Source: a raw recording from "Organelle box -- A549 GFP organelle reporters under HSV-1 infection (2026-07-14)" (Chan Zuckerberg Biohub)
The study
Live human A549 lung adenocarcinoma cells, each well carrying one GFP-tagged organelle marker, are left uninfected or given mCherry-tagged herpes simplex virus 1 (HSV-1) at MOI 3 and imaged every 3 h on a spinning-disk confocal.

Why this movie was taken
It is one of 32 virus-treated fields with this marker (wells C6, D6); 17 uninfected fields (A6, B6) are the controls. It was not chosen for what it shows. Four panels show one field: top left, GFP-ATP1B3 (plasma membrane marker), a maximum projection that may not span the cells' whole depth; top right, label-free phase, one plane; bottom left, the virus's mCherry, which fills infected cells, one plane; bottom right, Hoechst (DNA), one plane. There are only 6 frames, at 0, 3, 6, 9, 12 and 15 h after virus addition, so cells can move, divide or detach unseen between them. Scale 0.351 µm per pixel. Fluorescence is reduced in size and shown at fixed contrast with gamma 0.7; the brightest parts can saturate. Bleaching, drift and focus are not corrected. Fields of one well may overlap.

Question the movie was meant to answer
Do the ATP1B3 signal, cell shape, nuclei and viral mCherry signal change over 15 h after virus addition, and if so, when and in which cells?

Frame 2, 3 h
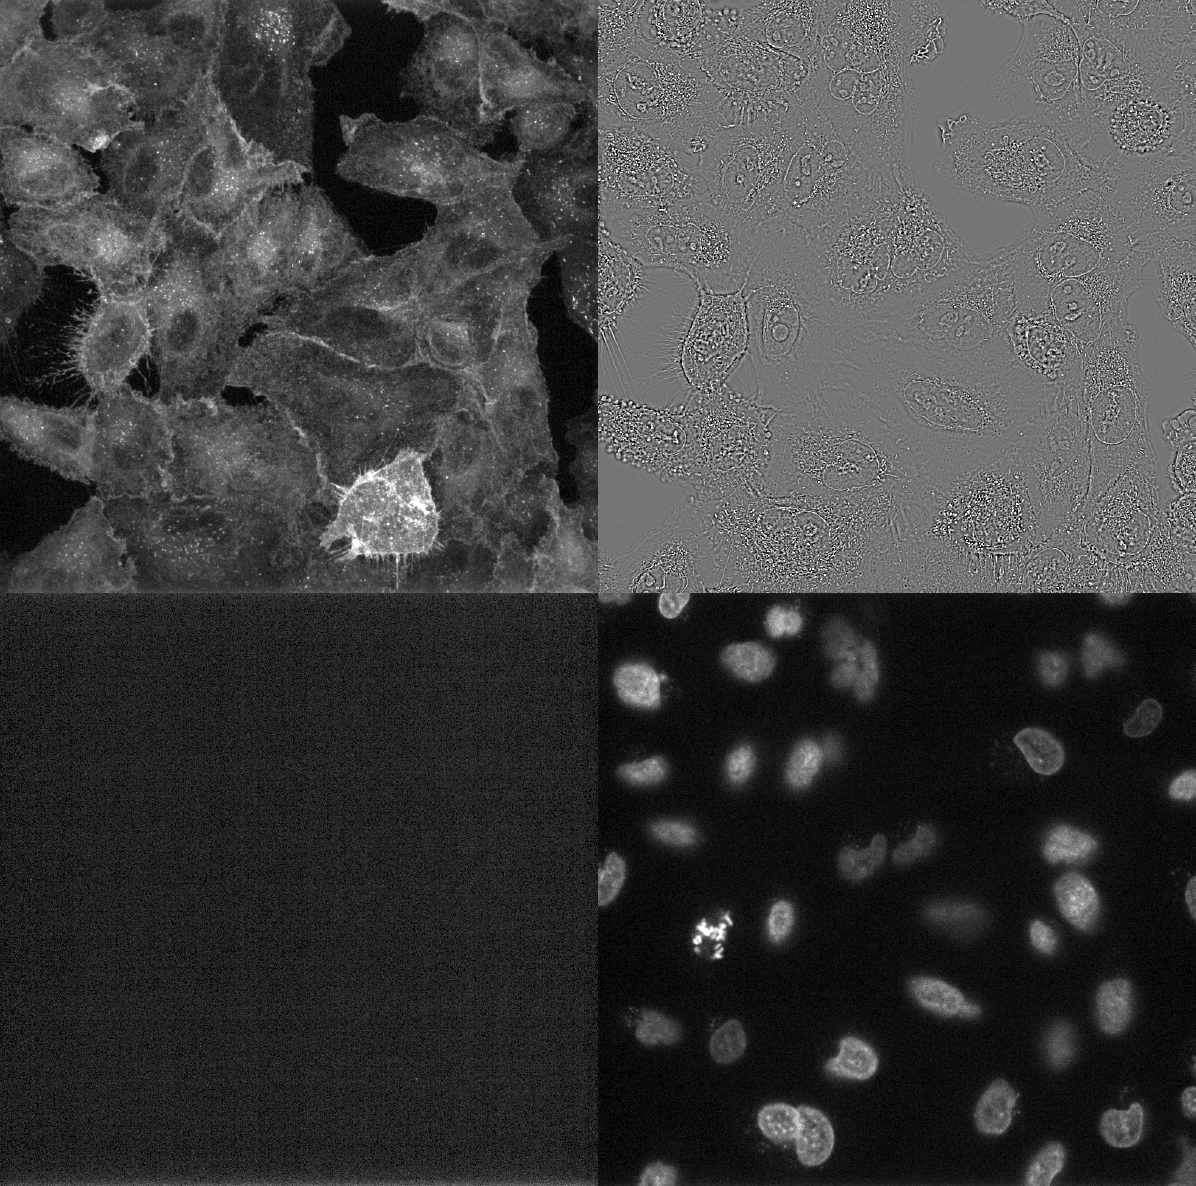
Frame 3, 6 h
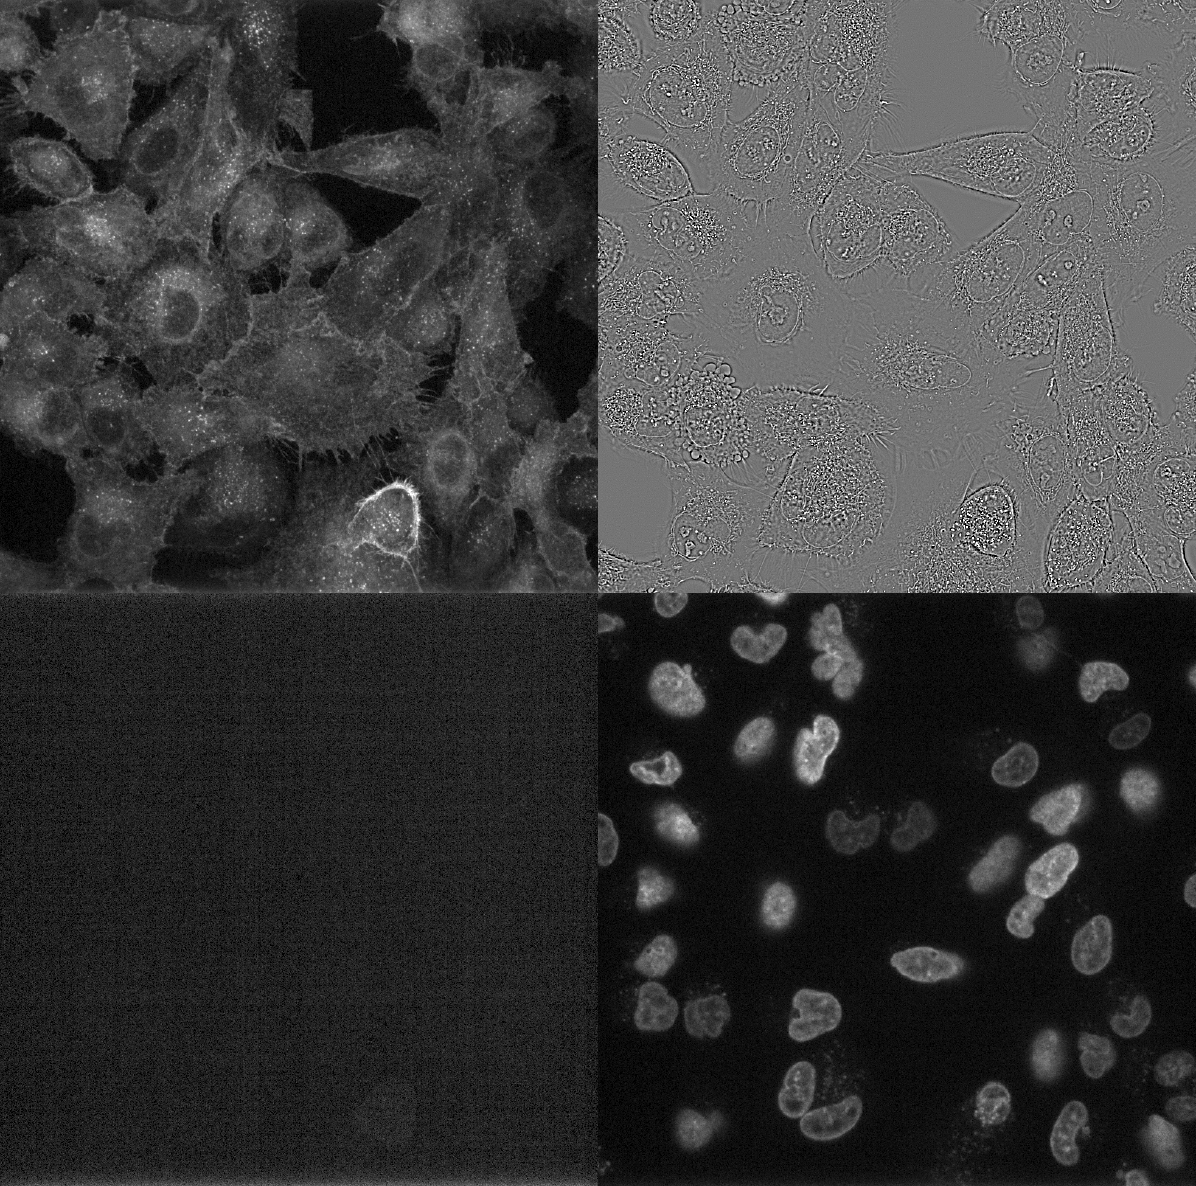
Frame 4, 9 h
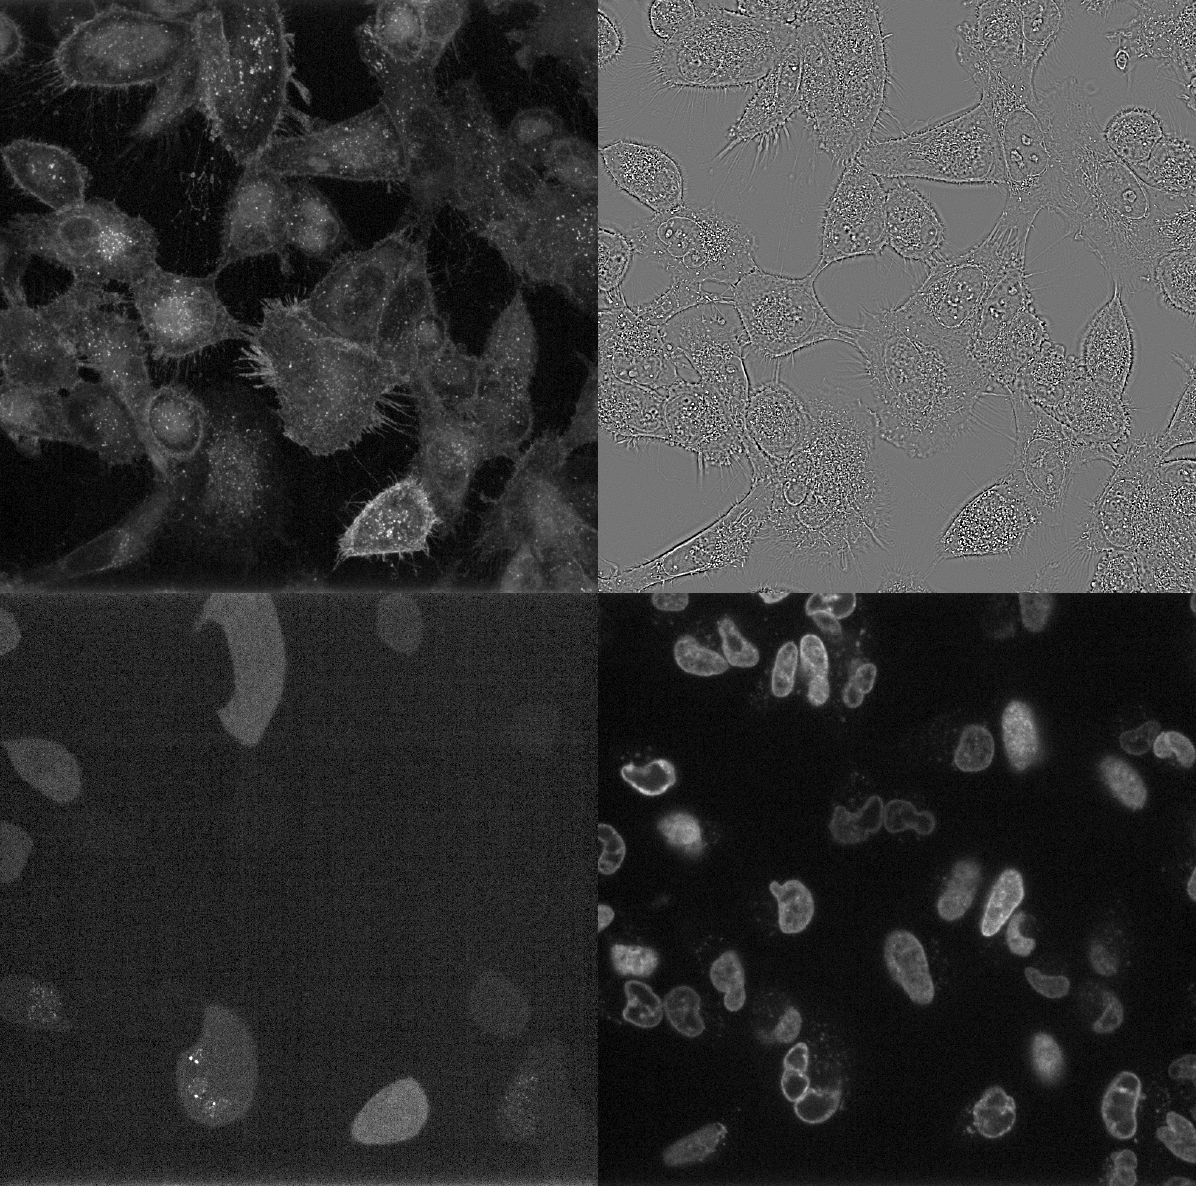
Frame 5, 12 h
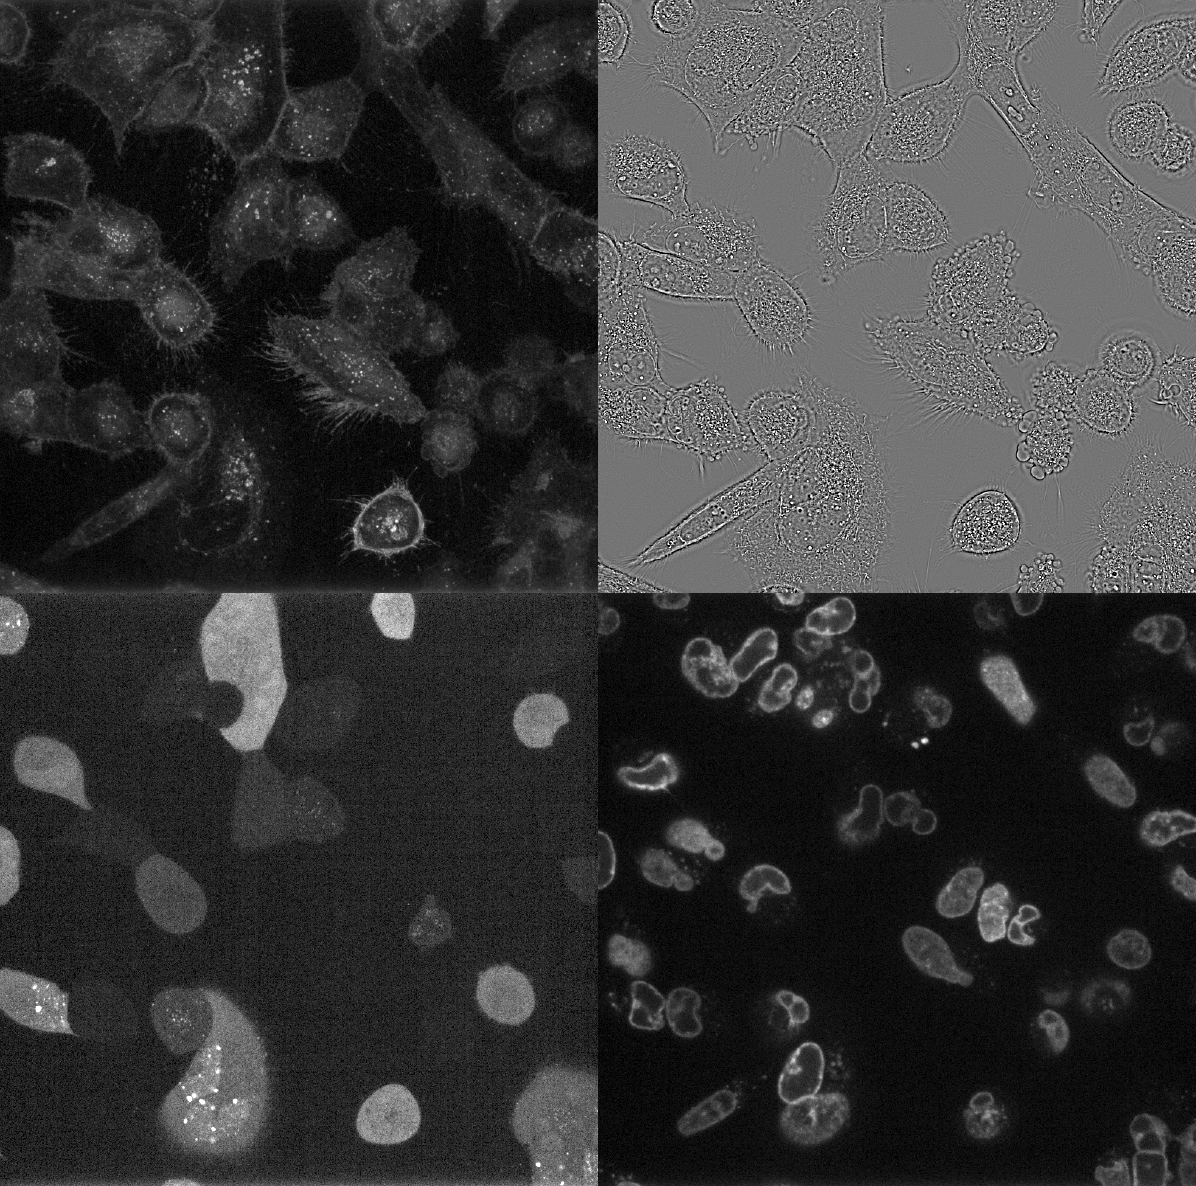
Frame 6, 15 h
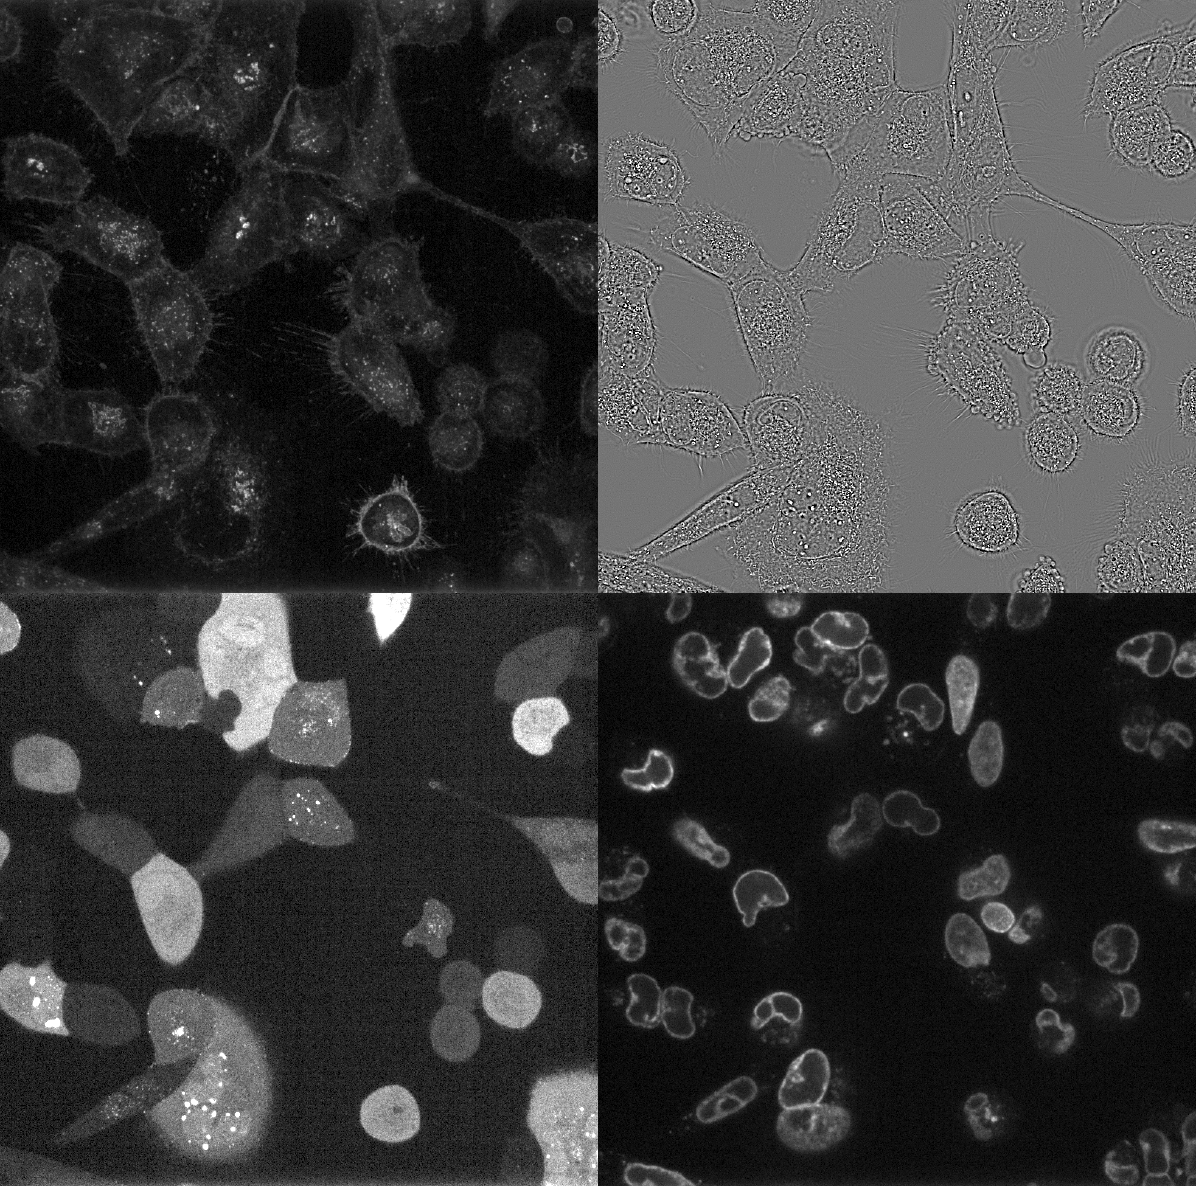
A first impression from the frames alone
ATP1B3 loss begins before the viral reporter appears and is similar in mCherry-positive and mCherry-negative cells. Frames and earlier measurements: total ATP1B3 is about 60% of its 0 h level at 6 h, when only one cell has faint mCherry, and about 16% at 15 h. It is similarly low in reporter-positive and reporter-negative cells at 9 h, while uninfected fields hold most of their signal. Established: HSV-1 virions deliver a host-shutoff protein on entry, so host membrane proteins can fall before new viral genes are visible. Inference: either nearly every cell received virus and ATP1B3 turns over quickly, or a diffusible or contact-borne signal lowers it in bystanders. Losing a Na,K-ATPase subunit could also change cell volume and adhesion, which would link it to the retraction that follows.

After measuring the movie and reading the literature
Membrane marker fades before the virus reporter shows
In four of four fields given herpes virus, the signal from a tagged sodium-pump subunit was already lower at 3 h and down to about half at 6 h, when only 7 of 139 counted nuclei showed the viral reporter, while four of four uninfected fields kept it; the cause was not tested.

What could not be tested comes first. These movies have no stain for incoming virus or ICP4, no shutoff-defective or inactivated virus, no measured half-life for tagged ATP1B3 and no described mock inoculum. The fall is seen; its cause is inferred.

ATP1B3 is a subunit of the sodium pump. In the main field its signal falls to 85% at 3 h, 61% at 6 h and 18% at 15 h. All four virus fields do this (46-61% at 6 h) and none of four uninfected fields does (94-115%), though these are only about two wells per arm. The drop precedes retraction in the main field, whose covered area is not reduced at 6 h. Intact-sheet interiors are at 53-61% v 67-91% in controls; that gap is narrow, because controls also dim as they crowd, one to 57% by 15 h. One virus field counts fewer nuclei at 3-6 h.

The reporter lags. Only 7 of 139 nuclei are mCherry-positive at 6 h, against 119 of 139 at 15 h. No clear GFP difference separates positive from negative cells, although positives may be lower at 9 h (p=.051) and groups are small at 6 and 15 h. 'Every cell' would be too strong early: at 6 h 18% of virus-field nuclei still exceed the control median; at 15 h none does. Overlap in the projection and an unknown signal floor could help make the groups look alike, but cannot explain a fall absent from controls.

Most early negatives were not lasting bystanders: 35 of 46 linked nuclei negative at 9 h were positive by 15 h (automatic links). The simplest reading is that most cells received virus, lost production of new protein and showed the reporter later. Host shutoff by vhs is fast at the RNA level, and vhs lowers another membrane protein, tetherin, though more slowly. Bright perinuclear spots leave room for active internalisation.

Evidence against a complete account remains. GFP falls equally in nuclei with neither mCherry nor a chromatin ring (98 at 6 h, 18 at 15 h), and 9 of 11 linked never-positive nuclei end below the control 5th percentile; the others are .56 and .73, in crowded groups. Such cells could hold silent virus (a check reports abortive infection among ICP4-negative cells), could be bystanders, or could be mislinked. The chromatin ring is itself a rough, focus-dependent marker, high in one field already at 3 h.

No paper comes with the record. The nearest, a proteomic time course, reports broad host-protein loss; its tables were not read. What is left as new is a live ATP1B3 course relative to reporter onset. A link to cell volume or adhesion is only temporal order, untested.

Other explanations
1. Active endocytosis or degradation caused by virus, added to shutoff (about 45% as contributor; not exclusive). For: edge GFP fades while perinuclear bright spots persist or enlarge by 12-15 h by eye; pUL56 changes the surface proteome. Against: the area of bright GFP structures falls, 7.8 to 1.5% of the panel, though that measure includes edges. Untested.

2. Bystander signal in uninfected cells (about 15% as a contributor). For: 9 of 11 linked never-positive nuclei and 18 unmarked nuclei at 15 h are low. Against: missing mCherry and chromatin change do not show absence of virus; 3 of the 11 retain more than the rest (.46, .56, .73). At least two of these overlap or round up with neighbours.

3. Inoculum, medium or pH effect on GFP or surface protein without viral gene action (about 12%). For: a shift shared by cells regardless of mCherry. Against: nothing in the images excludes it; the record describes no mock inoculum.

4. Bleaching, focus, projection depth, crowding or retraction (about 5% as main cause). Against: controls on the same 3 h schedule keep total GFP, and covered area is not reduced at 6 h in the main field. For, as a partial contributor: control cells dim per area; cell counts fall in D6_7; HSV cells round later and GFP projection may miss their tops.

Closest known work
Nearest opened: PMC7539533, HSV-1 time-course proteomics in HaCaT, MOI 10. Same: broad host-protein loss, >2-fold for 496 proteins, ascribed generally to shutoff, and surface profiling at 6 h. Differs: bulk lysates; most changes late; strongest losses ascribed to targeted degradation, not shutoff. ATP1B3 was not found in the searched text; its tables, unread, may list it.

PMC3838292 (opened): vhs-dependent loss of the membrane protein tetherin. Differs: HeLa; slower (1.2-fold by 8 h, 3.4-fold by 16 h).
PMC7925104 (opened): vhs RNA decay rate; RNA in fibroblasts.
PMC6570482 (opened): live single cells, MOI 2, 45% ICP4-negative, interpreted as abortively infected; no membrane marker.
PMC13644772 (opened): pUL56 removes neuronal ion channels; no Na,K-ATPase passage returned.
PMC8283768 (opened): in uninfected A549, ER-form Na,K-ATPase beta falls about 50% after 1 h cycloheximide; surface form much slower under normal CO2. This concerns beta1 and does not give the needed half-life.
PMC7948757 (opened): staged HSV-1 reporter; no ATP1B3.
PMC5378911 (abstract only): marginated chromatin in HSV-1.

Left as new: a live ATP1B3 time course in A549 set against reporter onset.

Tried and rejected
- Two GFP populations at 6 h: none obvious; spread only slightly above control (sd of log .36 v .31). No formal mixture test.
- Early reporters losing GFP first: 9 h GFP, p=.98, automatic links; 3 h gaps leave identity unverified.
- mCherry level against GFP: rho -.10, -.15, -.09, -.05 at 6, 9, 12, 15 h, none significant.
- Ring index against GFP: rho -.06 and -.14 at 6 and 9 h (not significant), -.19 and -.18 later (significant, weak).
- Display and projection: maximum projection mixes overlapping cells and perinuclear discs include neighbours, both of which blur positive/negative differences. An unknown autofluorescence or noise floor would compress values at 15 h, so similarity there is weak evidence. Saturation is at most 0.18% of main-field pixels and small elsewhere. These could help produce the similarity, but not the field-wide fall absent in controls.
- Per-nucleus totals were not relied on: single-plane nucleus counts vary with focus.

